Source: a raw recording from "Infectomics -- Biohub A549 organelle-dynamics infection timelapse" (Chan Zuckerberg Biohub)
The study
Live human A549 lung adenocarcinoma cells carrying fluorescent reporters were filmed in 3D over time on Mantis, a combined label-free and light-sheet microscope, under three conditions: uninfected (well B2), dengue virus at MOI 5 (B3) and Zika virus at MOI 5 (B4), 81 fields each. The collection was made to record organelle dynamics during infection.

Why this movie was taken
It is one of the Zika fields (well B4), not chosen for what it shows, and may be uneventful. Left panel: fluorescence, green = CAAX-mScarlet (plasma membrane), magenta = H2B-IFP (nucleus). Right panel: label-free phase of the same field, one plane. No channel reports which cells are infected. There are 11 frames, 120 min apart, from 5 h to 25 h after infection (taking the archive's 'hours post perturbation' as the first frame); virus was added before filming. Scale 0.260 µm per pixel; no clock is printed. The fluorescence is a projection that may not span the cells' whole depth, shown with gamma 0.7 and fixed contrast; the brightest parts can saturate. Bleaching, drift and focus are uncorrected. Fields of one well can overlap, so they are not independent replicates.

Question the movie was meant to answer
Do the shape, membrane, nuclei, number or behaviour of cells exposed to Zika virus change over this period, and if so how and when?

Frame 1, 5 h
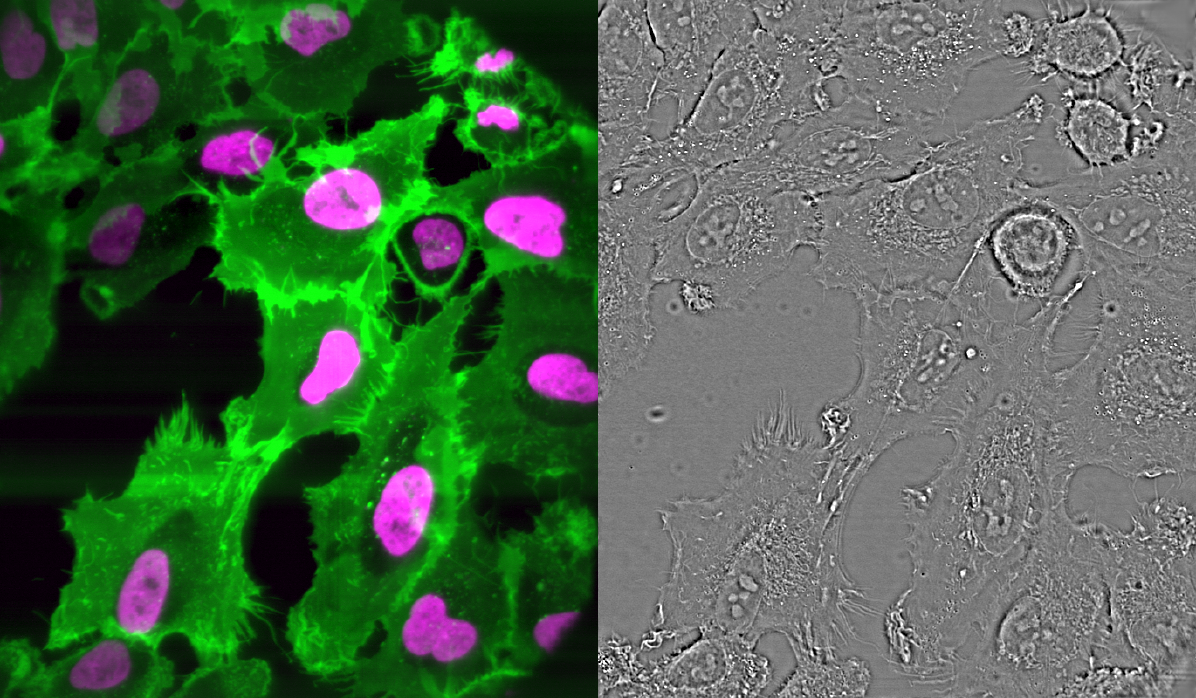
These A549 cells are a lung adenocarcinoma epithelial line that spreads, crawls and divides on glass in a loose sheet. CAAX-mScarlet, held in the inner leaflet by its lipid tail, outlines the plasma membrane, while H2B-IFP marks chromatin. In other work, Zika enters by endocytosis, remodels the ER around the nucleus into replication sites, and releases progeny from roughly half a day onward. Overt rounding, vacuolation and death often come later, so the 5–25 h window tests for early changes. At MOI 5 most cells probably met virus, but no marker shows which are infected.

At 5 h the population looks largely healthy. Most cells are flat and adherent, with smooth oval nuclei, distinct nucleoli, and granular organelles clustered around the nucleus. They bristle with filopodia or retraction fibres at free edges, and their membranes overlap where neighbours meet, making the signal brighter there. Open gaps leave room to migrate.

Two adjacent rounded cells with small, compact chromatin are probably daughters finishing mitosis. Another rounded cell, still tethered by thin fibres, has mottled, indented chromatin; it could be entering or leaving division, or detaching and dying. Its fate in later frames should help decide. One nucleus is lobed, common in this aneuploid line and not evidence of infection.

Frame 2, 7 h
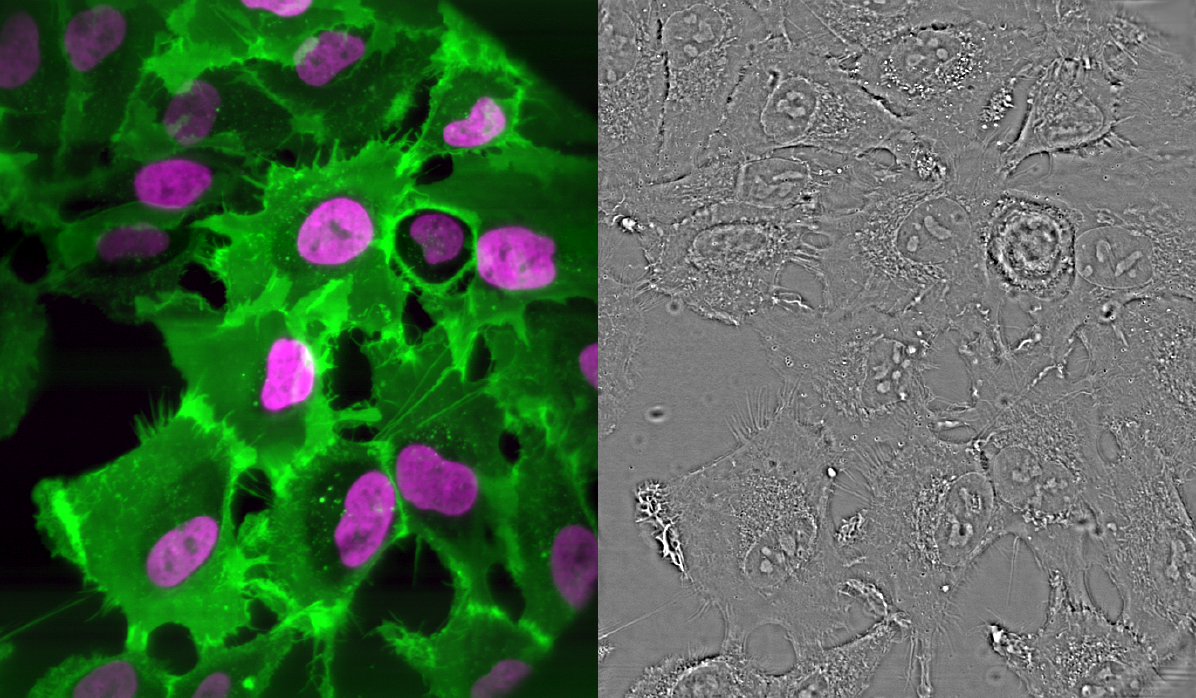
The sheet is mainly rearranging by crawling. The cell with the lobed nucleus has moved up against its neighbour, carrying that lobed shape with it, and cells have spread across much of the gap between them. Long straight membrane threads now cross this area, probably retraction fibres left by withdrawing edges. The large cell beside the open space has gathered a thick, folded membrane ruffle at its outer margin.

Where the two rounded cells lay, at least one cell is now flattened, with a larger, indented nucleus. This fits a daughter re-spreading after division, although two hours between frames leaves the second daughter's position uncertain.

The other rounded cell has neither spread nor divided. Its notched nucleus remains intact and uncondensed, making ordinary mitosis unlikely. Neighbours press closely around it; it may be detaching, stressed or partly enclosed, and nothing ties this to Zika. Elsewhere nuclei and nucleoli look normal, without obvious widespread infection damage.

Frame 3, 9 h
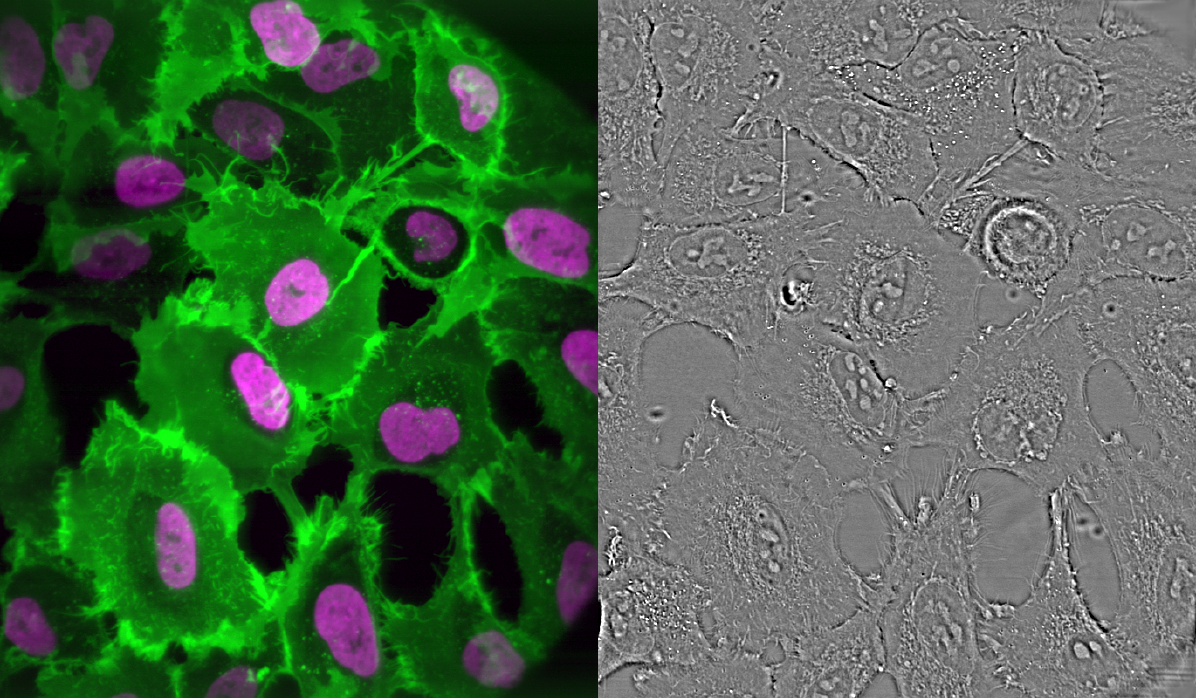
The cells are still crawling, making and breaking contacts rather than becoming a fixed sheet. The central cell has spread a broad lamella over the gap below it, its nucleus following, and its leading margin is now a ruffled rim against its neighbours. Actin-driven protrusion with new adhesions probably powers this. Below, the cell with the lobed nucleus and its partner have parted. Their nuclei now lie far apart, with large scalloped openings and taut, fibre-fringed bridges between the cells, so the contact seen at 7 h was temporary. The large cell nearby has replaced its single thick ruffle with ruffles around most of its edge, suggesting lost polarity.

The rounded cell persists, its nucleus now more deeply notched but uncondensed and unfragmented. That further weakens mitosis and does not yet look like apoptosis; enclosure by neighbours or stalled detachment remain possible.

No new rounding or obvious vacuolation appears, so any Zika replication is not yet visibly altering most cells.

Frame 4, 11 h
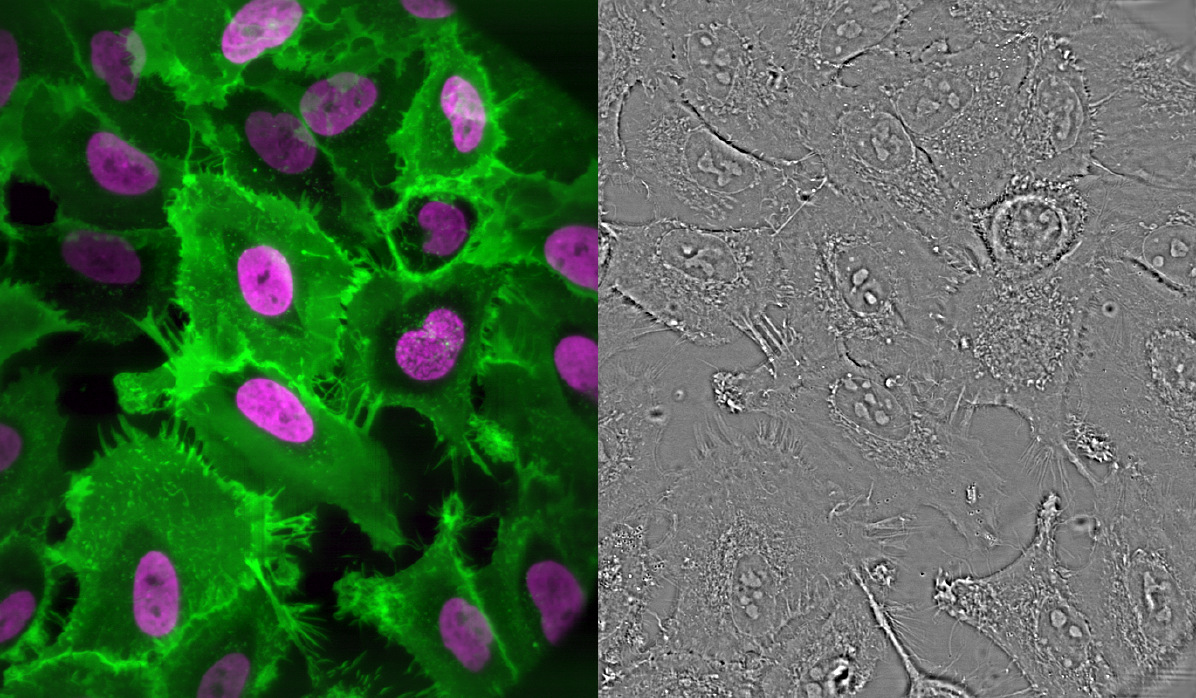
The cell with the lobed nucleus now appears to be preparing to divide. Its H2B has changed from fairly even to a coarse, thread-like mottling, and its nucleoli and nuclear outline are hard to find in phase. This fits chromatin condensing in prophase, as condensins compact the chromosomes. The cell is still spread, so it has not yet rounded up for mitosis. Early stress-related condensation is the alternative; a metaphase plate or daughters at 13 h would settle it.

Migration continues below. The cell beside the central one has polarised, extending a smooth, tapering lamella into the gap, and its indented nucleus has become a smooth, elongated oval. Bridges around the openings have broken or withdrawn, leaving fringed margins, while the large cell now shows comb-like spikes where it had thick ruffles, probably adhesions holding as its edge pulls back.

The rounded cell persists with a deeply notched, intact nucleus. Nothing here is specific to Zika; if prophase is correct, this cell has not been blocked from entering mitosis.

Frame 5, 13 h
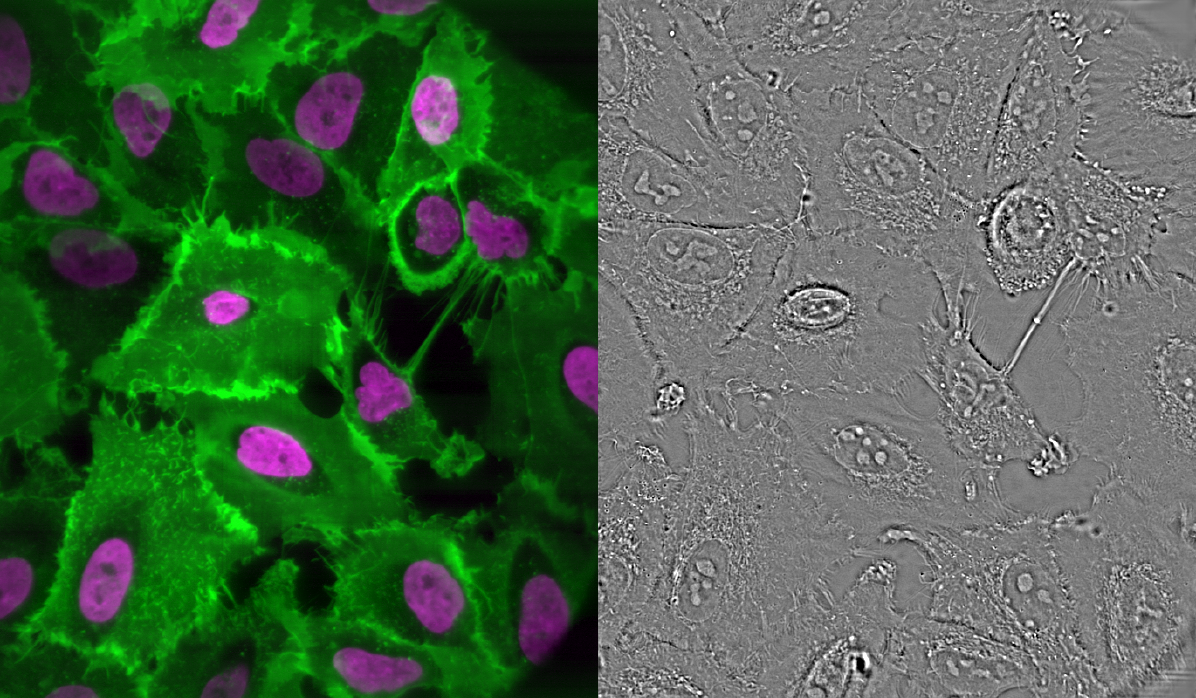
The cell suspected of prophase at 11 h has divided. Two similar, lobed daughter nuclei now lie on opposite sides of its former position, one beside the rounded cell and one near the central cell. A thin, straight membrane stalk joins the two cells, probably the cytokinetic bridge not yet cut by abscission, with retraction fibres beside it. The daughters are already spreading and pulling apart, leaving the mother's territory open. Lobing like this is common as nuclear envelopes re-form, so this cell completed mitosis within two hours despite virus exposure.

The central cell has changed differently: its detected H2B has gone from a large oval of about 225 µm² to an angular patch of about 90 µm², with roughly a third of the earlier signal, inside a wider, sharply rimmed nuclear outline in phase. The nucleus has probably narrowed and lifted, carrying part of its chromatin beyond the projection. Early pyknosis is less likely, because the remaining chromatin is no brighter and the cell stays broadly spread and ruffled, without blebs; its fate should tell. One cell cannot tie this to Zika.

The rounded cell persists, its notch now shallower, which argues against progressive nuclear breakdown.

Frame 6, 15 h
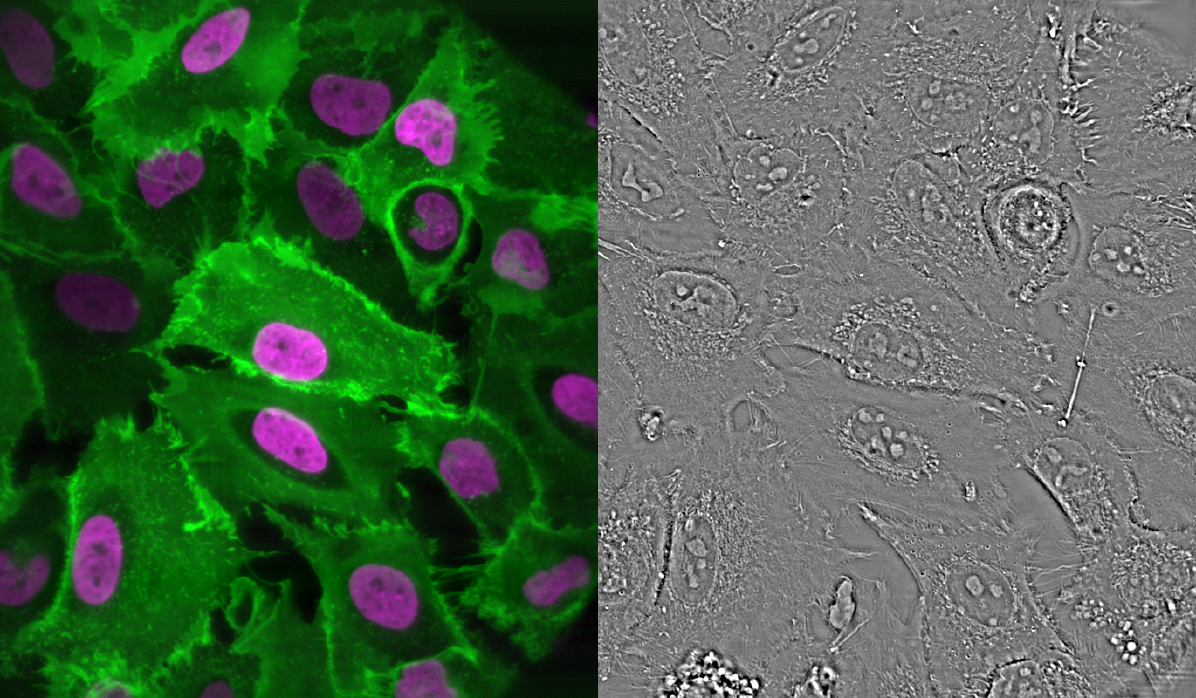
The central cell's nucleus has recovered: the angular H2B patch is again a large, smooth oval of about 245 µm², with visible nucleoli and its earlier H2B signal restored. Apoptotic condensation does not normally reverse this way. Mechanical deformation and lifting out of the projection are likelier than loss of chromatin, perhaps as the cell reshaped; it has since elongated beside its neighbour.

The daughters are completing their return to interphase. Their lobed nuclei have rounded and nucleoli have re-formed as both cells spread apart. The stalk between them is now a thin straight strand with a central bead, probably the midbody; whether abscission has finished is unclear.

The rounded cell persists, with an intact, notched nucleus. At the lower edge, where a flat cell lay at 13 h, a dense mass of refractile bubbles now covers a nucleus that is still visible. This looks like vigorous membrane blebbing and may be the start of death. Smaller bubbles line the retracting margin of a cell at lower right whose nucleus is intact, so they are probably local blebs. Zika can cause vacuolation in other work, but these bubbles sit at cell surfaces and most cells here still look normal.

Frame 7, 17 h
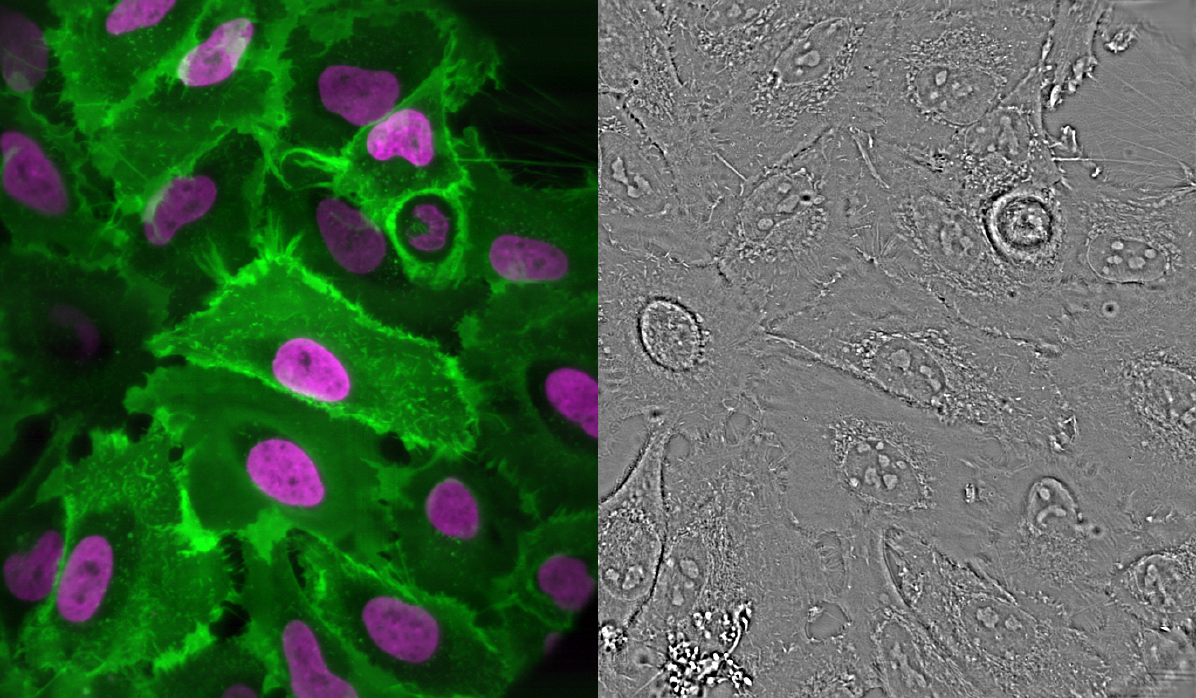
The two daughters now seem to have separated. The strand and bead between them are gone, so abscission has probably finished, though tearing or retraction is possible. Both have smooth oval nuclei with nucleoli, completing their return to interphase. Migration has closed most of the openings around the lower daughter as the central cell's partner and the cells below spread broad lamellae. The central cell keeps a normal nucleus, supporting recovery.

At the left, one flat cell's nucleus has become a sharply rimmed, granular oval in phase, still about 16 µm across, while only a dim crescent of its H2B is detected. The nucleus has probably lifted mostly beyond the projection rather than shrunk; the cell itself remains spread.

At the lower edge, the blebbing cell looks more like a dying one. Its refractile bubbles have spread in over the neighbouring cell, and the nucleus seen among them at 15 h is gone, leaving only faint H2B specks. The small bubbles at lower right have vanished while that cell keeps an intact nucleus, as expected of transient blebs.

The rounded cell's chromatin is smaller and more deeply notched, reviving the possibility of decline.

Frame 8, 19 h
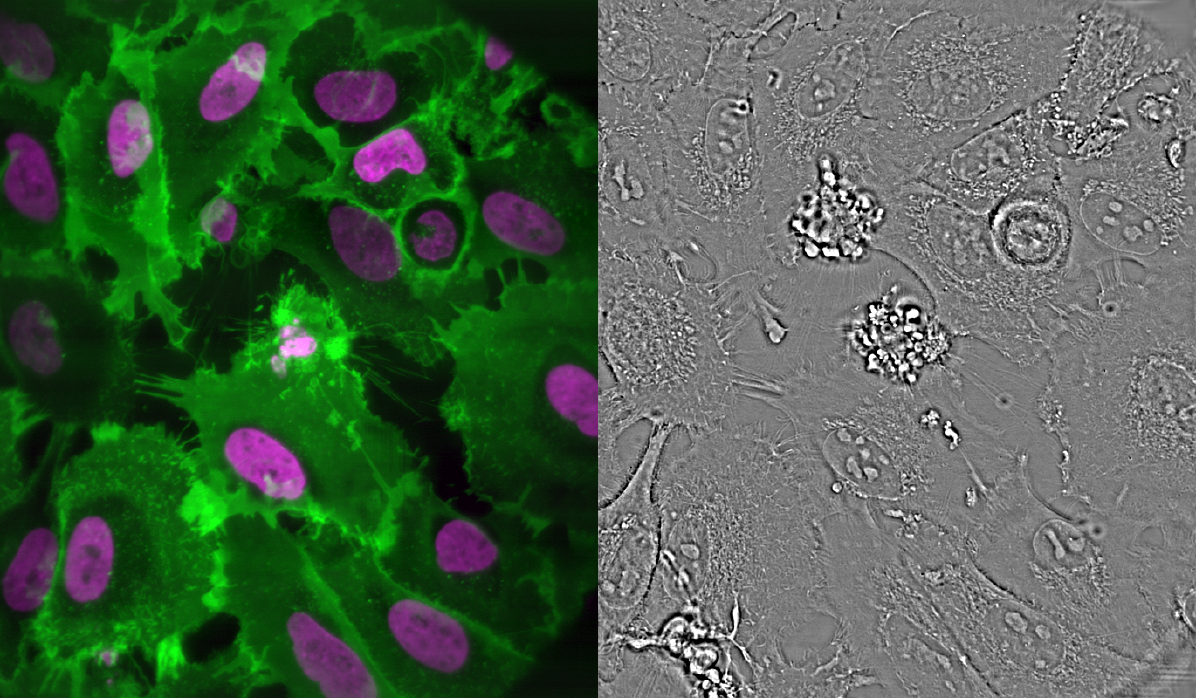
The central cell has died, apparently by apoptosis. At 17 h it was broadly spread with an intact nucleus; now its chromatin is broken into small, dense H2B masses inside a cluster of refractile membrane blebs, leaving fine retraction fibres. Caspase-driven chromatin cleavage and actomyosin contraction probably underlie this. Its partner keeps a normal nucleus and has spread toward or under the remains. A second blebbing cluster lies just above, around a compact but unfragmented nucleus: a flat cell whose nucleus covered about 230 µm² at 17 h and now covers about 95 µm², probably at an earlier stage of death. The lower-edge cell, which began blebbing first, has drawn into knotted refractile remains holding small H2B fragments, so it too has probably died.

The left cell's nucleus is again larger and its sharp rim gone, so its 17 h change was not death. The central cell's earlier recovery therefore did not guarantee survival.

The rounded cell persists, ringed by membrane as it was at 5 h; enclosure remains possible. In other work Zika's ability to kill A549 cells depended on their interferon response: cells lacking the RNA sensor RIG-I underwent apoptosis, while wild-type cells largely resisted a low dose (PMC7349056). Infection here is unmarked, and most cells remain spread and intact.

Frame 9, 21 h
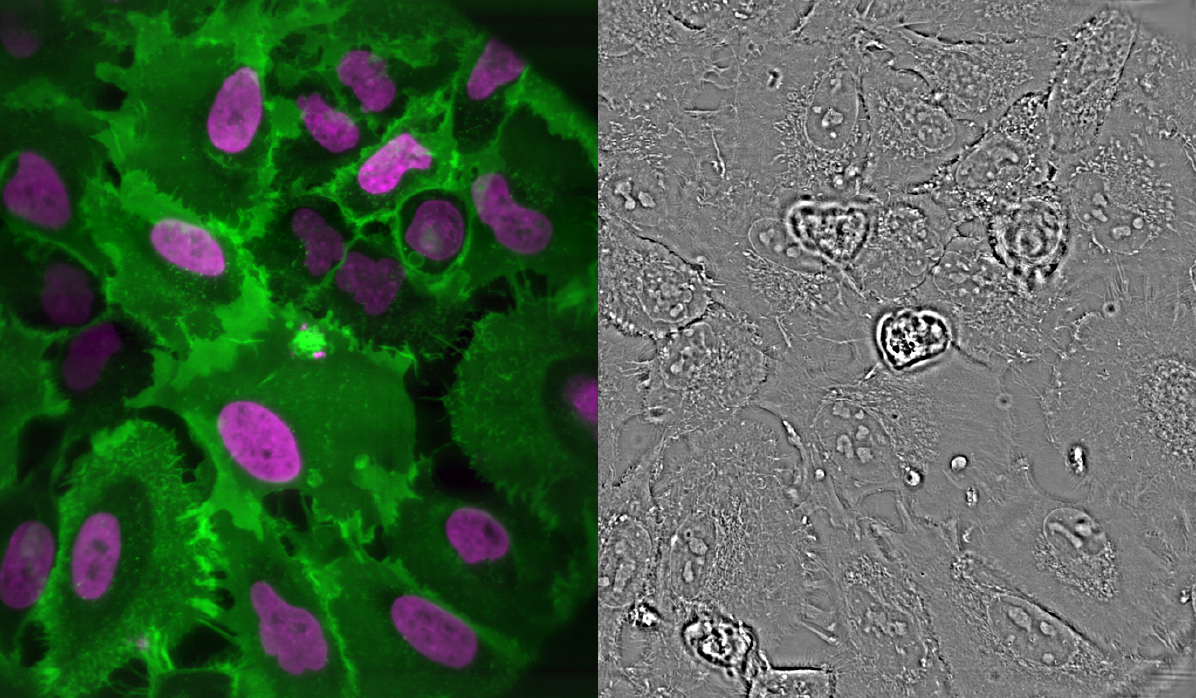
Division and death are now running side by side. Three interphase cells have probably divided since 19 h: one above the rounded cell, one beside it and one at the left each had a single nucleus, and each place now holds two smaller ones. In the last two cases the parent's dim H2B is matched in both nuclei. The lobed outlines of several fit newly re-formed envelopes, although mitosis itself fell between frames. Virus exposure is therefore not stopping division across the field.

The three dying cells have condensed. The central cell's blebs have drawn into a compact, sharply rimmed body with a few small, dense H2B beads at its rim, so part of its fragmented chromatin remains packed there and the rest may be degraded, shed or outside the projection. The upper cluster has also shrunk, and its small nucleus is no longer detectable, perhaps lost or lifted out of the projection. The lower-edge remains have rounded up with a single H2B speck. Living neighbours have spread around and under these bodies.

The rounded cell's nucleus is larger and fuller, with its notch largely gone, which weakens the decline I suggested at 17 h.

